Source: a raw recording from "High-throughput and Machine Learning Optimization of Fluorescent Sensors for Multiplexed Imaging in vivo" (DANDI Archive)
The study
The project optimizes genetically encoded fluorescent sensors and asks how well they report neuronal activity in vivo. Neurons in primary visual cortex of living mice expressed one calcium indicator, green (eGCaMP2+ or jGCaMP7s) or red (jRGECO1a or jRCaMP1b), and several fields and depths were filmed by two-photon microscopy.

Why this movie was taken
It is one of many recordings in the collection, not chosen for what it shows. Mouse C01 (labelled "Control" in the metadata, age P90), imaging site 1, field 1, 100 µm deep, expresses jRGECO1a, a red indicator that brightens as calcium rises with firing; excitation was 1100 nm. Drifting gratings were shown, but their times and directions are not in the file. Left: fluorescence in gray, fixed contrast. Right: same field, dF/F against each pixel's 25th percentile in this clip, from -7.7% (black) to +111.7% (white), lightly smoothed; fine flickering grain is noise. The 150 frames cover 0 to 59.6 s, about 0.4 s apart, each averaging 12 raw frames (30 Hz); this is an excerpt from the later part of a longer recording, so brief events are blurred. No motion or bleaching correction; scale not recorded; orientation may be rotated or mirrored.

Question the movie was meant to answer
Does jRGECO1a fluorescence change in these neurons during the visual stimulation session, and if so, where, when and by how much?

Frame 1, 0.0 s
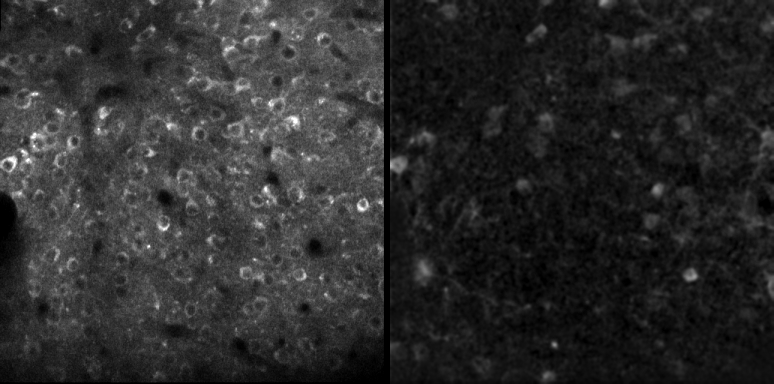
These are neurons in the upper layers of mouse primary visual cortex, probably mostly layer 2/3 pyramidal cells with some interneurons, embedded in neuropil of dendrites and axons. Many somata appear as rings because jRGECO1a fills the cytoplasm and is largely kept out of the nucleus; the dark round and elongated gaps are mostly blood vessels, which carry no indicator. Some bright specks may be indicator accumulated in lysosomes, which is known for jRGECO1a.

When a neuron fires, voltage-gated channels admit calcium, which binds the sensor's calmodulin domain and brightens its red fluorophore; pumps and exchangers then clear the calcium over hundreds of milliseconds or longer. In mouse V1, many cells fire preferentially to particular grating orientations or directions, so each grating should recruit a different, sparse subset. The movie tests whether such calcium rises occur, where and how large.

Activity is already sparse but present. A few scattered somata stand well above their own baselines, the strongest in the close-up by roughly half or more, while most neighbours stay near baseline. Raw brightness is a poor guide to firing, since it also reflects expression. Faint neuropil signal suggests weak input or process activity. Without stimulus times, evoked and spontaneous firing cannot be separated.

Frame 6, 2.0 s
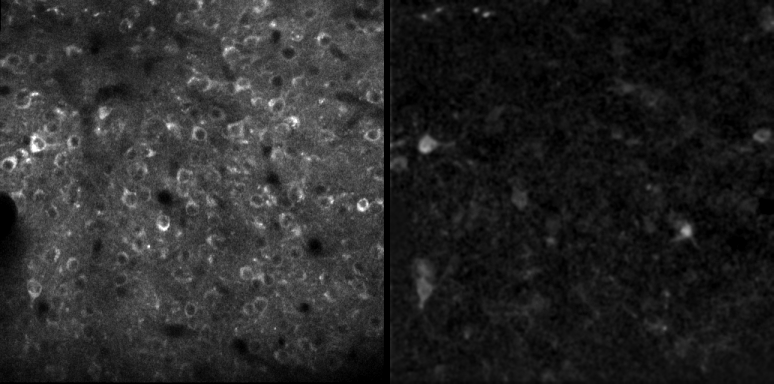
The active set of neurons has turned over within two seconds. Most somata that were raised at the start lose their jRGECO1a signal over about a second, as expected when firing stops and pumps and exchangers clear calcium while the sensor releases it. One brightens briefly at 0.4 s before fading too, and by 1.2 s the field is close to quiet.

By 1.6 s a different, sparse group responds. One neuron brightens abruptly in both its soma and the dendrites leaving it. The dendrites dim by 2.0 s while the soma stays bright, perhaps because thin processes, with more membrane per volume, clear calcium faster. Another, near the large vessel, rises over two frames to well over half above baseline, and a ring-shaped soma at the opposite edge joins at 2.0 s, its nucleus still dark. Dendrites and soma rising together suggest a spike burst. The switch could reflect a new grating, but spontaneous firing would look the same.

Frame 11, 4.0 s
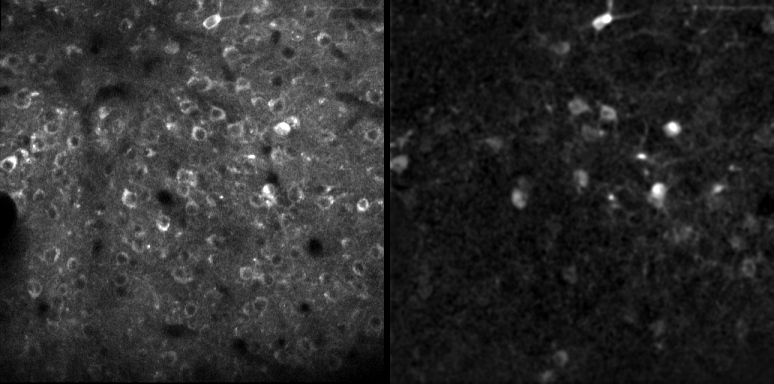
The network steps from a near-quiet state into a coordinated bout of firing. The earlier cells keep decaying through 2.4 s, while the ring-shaped soma at the edge peaks and then fades. A few neurons lead from 2.8 s. One of them lights its dendrites at 3.2 s; by 3.6 s those processes have largely dimmed while its soma fades more slowly, supporting faster calcium clearance in thin branches.

The main recruitment comes at 3.2 to 3.6 s, when at least five more scattered neurons jump within one or two frames. Two of them go from baseline to around +100% or more, one with the processes leaving it, and both stay bright at 4.0 s. Such a step points to shared input arriving at many cells together, followed by stragglers.

Small compact spots also brighten and dim, so these are probably dendrites crossing the plane rather than lysosomal indicator, which should not switch so quickly. Neuropil rises by a few percent in step with the somata, as a common afferent volley would produce. A grating onset fits this well, but a single bout cannot exclude a spontaneous network event.

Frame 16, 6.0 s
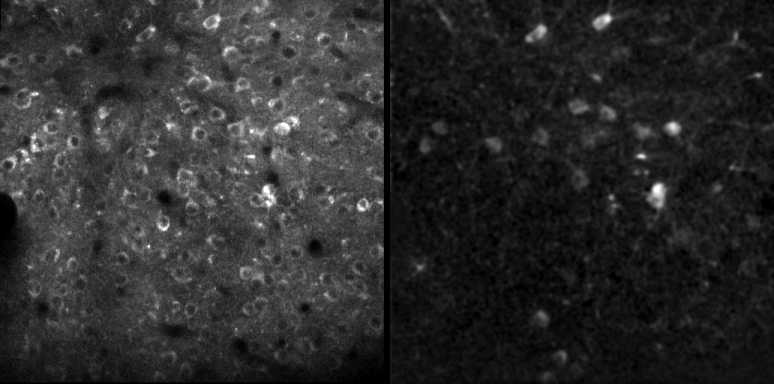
The bout continues as a relay: individual neurons fire at staggered times while total activity stays sparse. Two neighbouring somata that were already moderately raised peak one after the other, the first at 4.4 s and the second at 4.8 s, then both decay over about a second as calcium is cleared. Their offset argues against a single shared input pulse. Two other adjacent cells follow a similar sequence, at 4.8 and 5.6 s, and near the earlier burst neuron another soma brightens sharply at 5.6 s.

Some neurons keep or renew their activity. The brightest soma near the central vessel stays near the display ceiling throughout, longer than the decays seen in its neighbours, so it probably keeps firing; at 6.0 s a cell abutting it also lights up. Another soma fades until about 5.2 s, then rises again by 6.0 s, suggesting a second burst. Such staggering could reflect different preferred phases of a drifting grating, or ongoing spontaneous activity.

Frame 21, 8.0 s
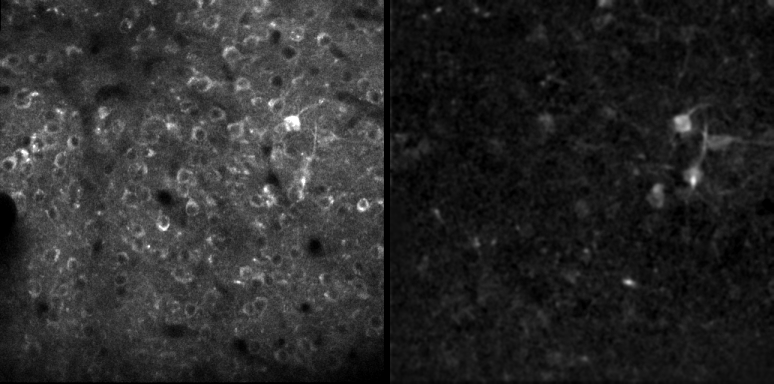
The bout ends collectively, and a small local group takes over. Most somata active at 6.0 s dim over about a second, and by 7.2 s neuropil is back at baseline, about 4 s after the abrupt onset, as if a shared drive had been withdrawn. The bright pair near the central vessel holds until about 6.8 s; its brighter soma then falls from about +96% to below +50% by 8.0 s, so prolonged firing is more likely than unusually slow clearance. Meanwhile, a lower soma rises at 6.4 s, peaks around 6.8 s and fades, so recruitment continues during the decline.

At 7.6 s, after a quieter moment, two neurons near that pair begin to brighten with their processes, and both are stronger at 8.0 s. One directly adjoins a soma that has just faded, so even close neighbours fire at different times. The other fills a long dendrite and its soma, as spikes spreading back into the dendrite could do; 0.4 s sampling cannot show which rose first. A nearby thick process rises in step, perhaps from a third cell. Their near-synchrony just after the bout suggests shared input, which could be a response to stimulus offset or spontaneous.

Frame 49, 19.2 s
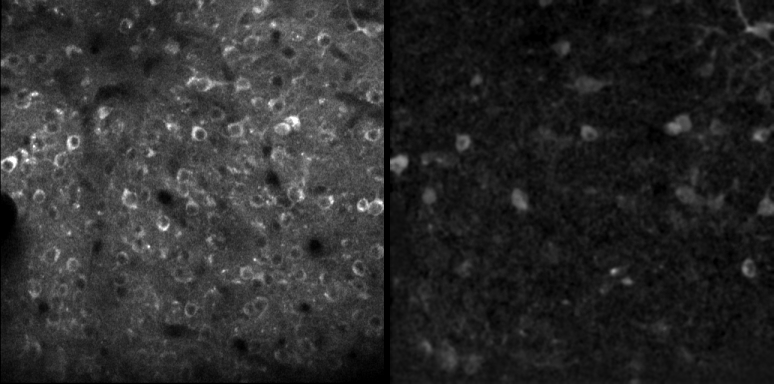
The network falls nearly silent at 9.6 to 10.8 s, then steps into a new bout at 11.2 to 11.6 s, about 8 s after the abrupt onset at 3.2 to 3.6 s. The active set is largely different, with somata and neuropil raised together on one side of the field. By 11.6 s two neurons reach about +110%: one already active in the first bout, another farther out. The second falls to about +65% at 14.4 s, rebounds to about +100% at 14.8 to 15.2 s and is nearly gone by 17.2 s, so it probably fired again. The first fades as the cell abutting it stays bright, so even touching neurons fire independently.

Between bouts the cortex is not silent. From 16.4 to 17.6 s a third, broader group fires, including an edge neuron that reaches the ceiling, and the neuron with the long dendrite returns at 16.4 to 18.4 s with the small spot active beside it at 8.0 s, suggesting shared input to that group. By 19.2 s many somata decay, while an upper-corner neuron starts to brighten with its branching dendrites.

An earlier jRGECO1a study in mouse V1 alternated 4 s gratings with 4 s blanks (PMC4846379). A similar schedule would explain an 8 s rhythm with changing membership, but no stimulus log confirms it.

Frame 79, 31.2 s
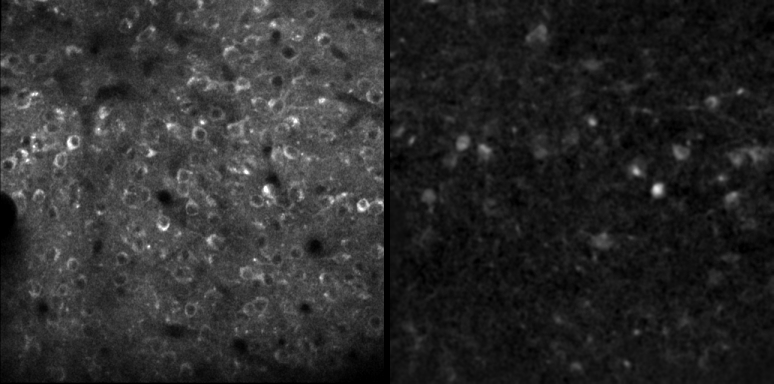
The network completes one bout, passes through a lull, and begins another, broader one on the same 8 s rhythm. At 19.2 to 19.6 s a new set switches on. The upper-corner neuron, with its branching dendrites, holds between about +75% and +100% until 23.2 s, and a lower neuron climbs to about +100% at 20.8 s. Responses lasting some 4 s exceed a single burst's decay, so these cells probably keep firing.

In the lull, one neuron of the abutting pair lights its soma modestly and its dendrites at 24.0 s; the dendrites dim by 25.2 s while the soma persists, again fitting faster clearance in thin branches. By 26.4 s only a small set, mostly lower in the field, is raised.

At 27.2 to 28.0 s neuropil rises by nearly 10% and many somata follow. Most are modest, but one reaches about +90%. Such field-wide onset fits shared input, a grating or an aroused state. A triangular edge neuron, nearly silent at 26.4 s, is bright again at 27.2 s.

A round soma beside a vessel climbs to about +100% at 30.4 s. It is the cell that stayed near the ceiling at 4 to 6 s, so it is a recurrently active neuron, and its sharp rises and falls in a stable field make a focal shift or lysosomal indicator unlikely.

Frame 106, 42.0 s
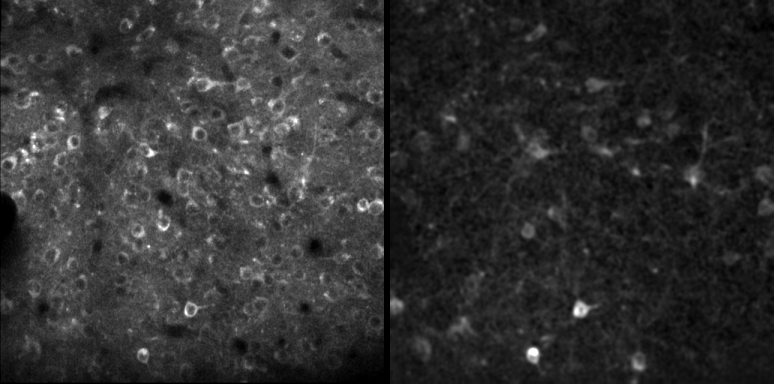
The network runs through a lull, then repeats an earlier response. At 34.0 s somata and neuropil are nearly quiet. At 35.2 s a compact bright structure lights with radiating processes; the processes have dimmed by 36.0 s while the centre stays bright, so that spot behaves like part of a firing neuron rather than lysosomal indicator. From 35.6 s many scattered cells step up over raised neuropil, several near +110%, and activity continues to about 39.2 s.

This bout begins about 8 s after the last onset and, more tellingly, about 32 s after the one at 3.2 to 3.6 s. Its members largely match: the compact structure, a neuron at the field's upper edge and the round vessel-side soma are all bright again, and seven of the twelve strongest cells of that first bout return. Recurrence of a particular cell set on a clock is what orientation-tuned neurons would do if the same grating orientation came round again.

By 40.8 s most cells have decayed, but one ring-shaped neuron stays visible because it joined late, at 39.2 to 39.6 s. By 42.0 s, between bouts, two lower neurons are strong, each weaker when active at 33.6 and 34.8 s, and the neuron with the long dendrite fills it again.

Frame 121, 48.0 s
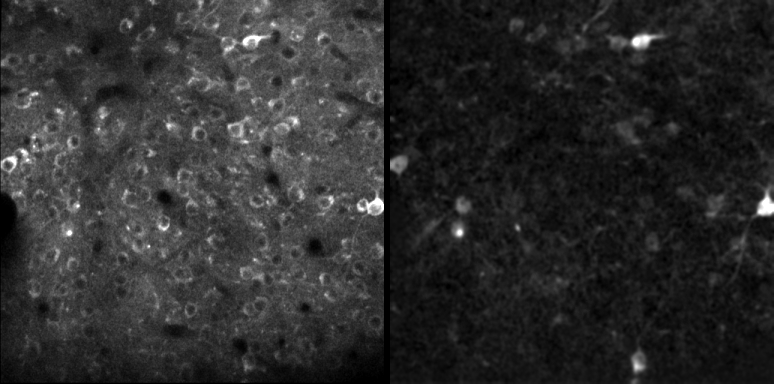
The network fires another bout that repeats an earlier one, clears almost completely, then recruits a small set. At 43.2 to 44.0 s many somata on one side jump together over locally raised neuropil, about 8 s after the previous onset and 32 s after the one at 11.2 to 11.6 s. The same outlying neuron and the same member of the abutting pair return to the ceiling, and the same long curved process lights. With no obvious bright soma attached, that process is probably a dendrite of a cell outside the plane, though a local dendritic event is possible. Two successive bouts have now each matched the one 32 s before it, which spontaneous firing would not readily produce; a repeating sequence of gratings driving differently tuned neurons is the likely cause.

At 44.8 s a neuron beside a round vessel goes from about +57% to the ceiling, with several dendrites filled. By 46.0 s those dendrites have dimmed while its soma remains bright. The outlying neuron stays at the ceiling until 45.2 s and fades by 48.0 s, so it probably fired repeatedly.

By 47.2 s the field is nearly quiet. At 48.0 s an edge neuron, near baseline at 47.2 s, reaches the ceiling and fills a long dendrite, while an elongated upper neuron also fires. These fall between the regular onsets, so spontaneous or offset-driven firing is more likely than a new grating.

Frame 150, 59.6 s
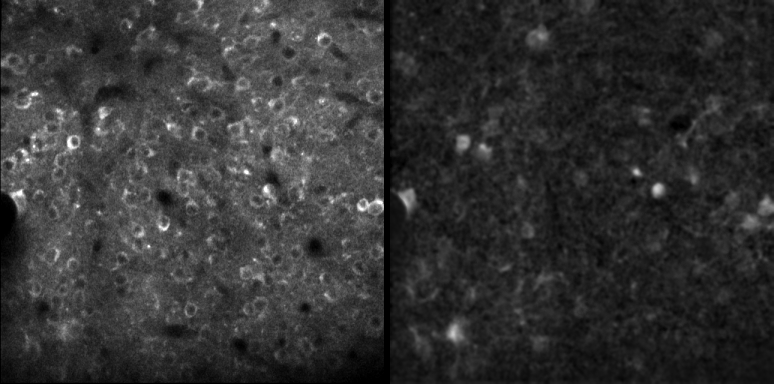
The network relays activity between sparse sets, goes quiet, and ends with a new field-wide response. A neuron below the large vessel is active from 50.0 s, reaches the ceiling at 53.6 s with several processes filled, then falls to about +40% by 55.6 s; its repeated rises suggest added spikes before clearance wins. At 51.2 s the upper-corner neuron jumps from baseline to about +96% with its branching dendrites, and a lower neuron is near +110% by 51.6 s. Both were active together from 19.6 s, so this is a third match at about 32 s, though new cells join.

The triangular neuron beside that vessel fires at 50.0 s, reaches the ceiling at 55.6 s with a thin process lit, fades by 58.4 s and partly recovers by 59.6 s. A ring-shaped soma peaks near 57.6 to 58.0 s.

After near-quiet at 58.4 to 58.8 s, neuropil rises by about 7% at 59.2 s and many somata step up at once. The round vessel-side soma reaches about +78%, and two adjacent somata exceed +50%, by 59.6 s; all three were in the broad response at 27.2 to 30.4 s. jRGECO1a thus reports cell-specific calcium rises that return on a 32 s cycle, strong indirect evidence for grating-driven, tuned firing. Without stimulus times, preferred directions remain unknown.

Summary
Neurons of visual cortex, probably mostly layer 2/3, fire sparsely, and each burst admits calcium that brightens jRGECO1a until pumps and exchangers remove it, here over about a second or longer. The population follows an 8 s rhythm. Bouts begin near 3.2-3.6, 11.2, 19.6, 27.2, 35.6, 43.2, 51.2 and 59.2 s, most lasting about 4 s and followed by a sparser interval, quietest near 10, 26, 34, 40.8, 47.2 and 58.4 s. Successive bouts recruit different cells, but each resembles the one 32 s earlier: 35.6 repeats 3.6 s, 43.6 repeats 11.6 s, 51.2 partly repeats 19.6 s, and the closing rise at 59.2-59.6 s begins to repeat 27.2 s. Some bouts are strong in individual somata; that at 27.2 s is broad, with neuropil up by nearly 10%. Other neurons fire between bouts, as at 8.0, 16.4-17.6, 42.0 and 48.0 s, so spontaneous or offset-driven activity is mixed in. Most cells stay near baseline at any moment.

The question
Yes, jRGECO1a fluorescence changes, clearly and cell by cell. The rises appear in scattered somata across the field and in some attached dendrites, with neuropil changes of up to about 10%. Averaged over active sites, fluorescence during the 4 s bouts is about twice as far above baseline as between them (about +9% against +5%). Many single-cell rises are modest, but several reach or exceed +110%, where the display clips, so true peaks are unknown. The tissue holds still, so motion is not the main cause. The stimulus log is missing, but a fixed 8 s rhythm with the same cells returning after 32 s is strong indirect evidence that gratings drive much of it. Which direction each cell prefers cannot be read.

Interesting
First, the 32 s return. Bouts four apart correlate at 0.54, 0.60 and 0.39 in which cells are active, against a mean of -0.13 for other pairs (permutation p about 0.01), and about a third of active sites repeat their own time course at 32 s. A published jRGECO1a experiment in V1 used eight directions, 4 s of grating then 4 s blank (PMC4846379). Such a schedule, stepped in order, would show the opposite direction, hence the same orientation, every 32 s; a four-stimulus cycle would look the same. Confidence in the repeat is high, in this schedule moderate. A second site in the same mouse shows only a weak bump near 32 s. The full recording, about 321 s, would test for a 64 s cycle, and the stimulus log would settle it.

Second, dendrites repeatedly dim before their somata (3.2-3.6, 24.0-25.2, 44.8-46.0 s), losing about half their signal in 0.4-0.8 s, perhaps through faster clearance in thin branches. The difference itself is fairly secure, but its cause is not, since dendritic signals are weak and somatic clipping or continued firing could exaggerate it. Unclipped 30 Hz traces with simultaneous electrical recording would help.

Third, a triangular neuron at the edge is silent until about 14.8 s, then active repeatedly, strongly at 47.6-49 s and after 56 s. Its peaks do not follow the bouts, unlike those of many neighbours, so it probably follows internal state or spontaneous input. Confidence is moderate: the field is stable and its raw fluorescence truly rises, but a small local axial shift is not excluded. Motion-corrected volumetric imaging with running and pupil records would test this.

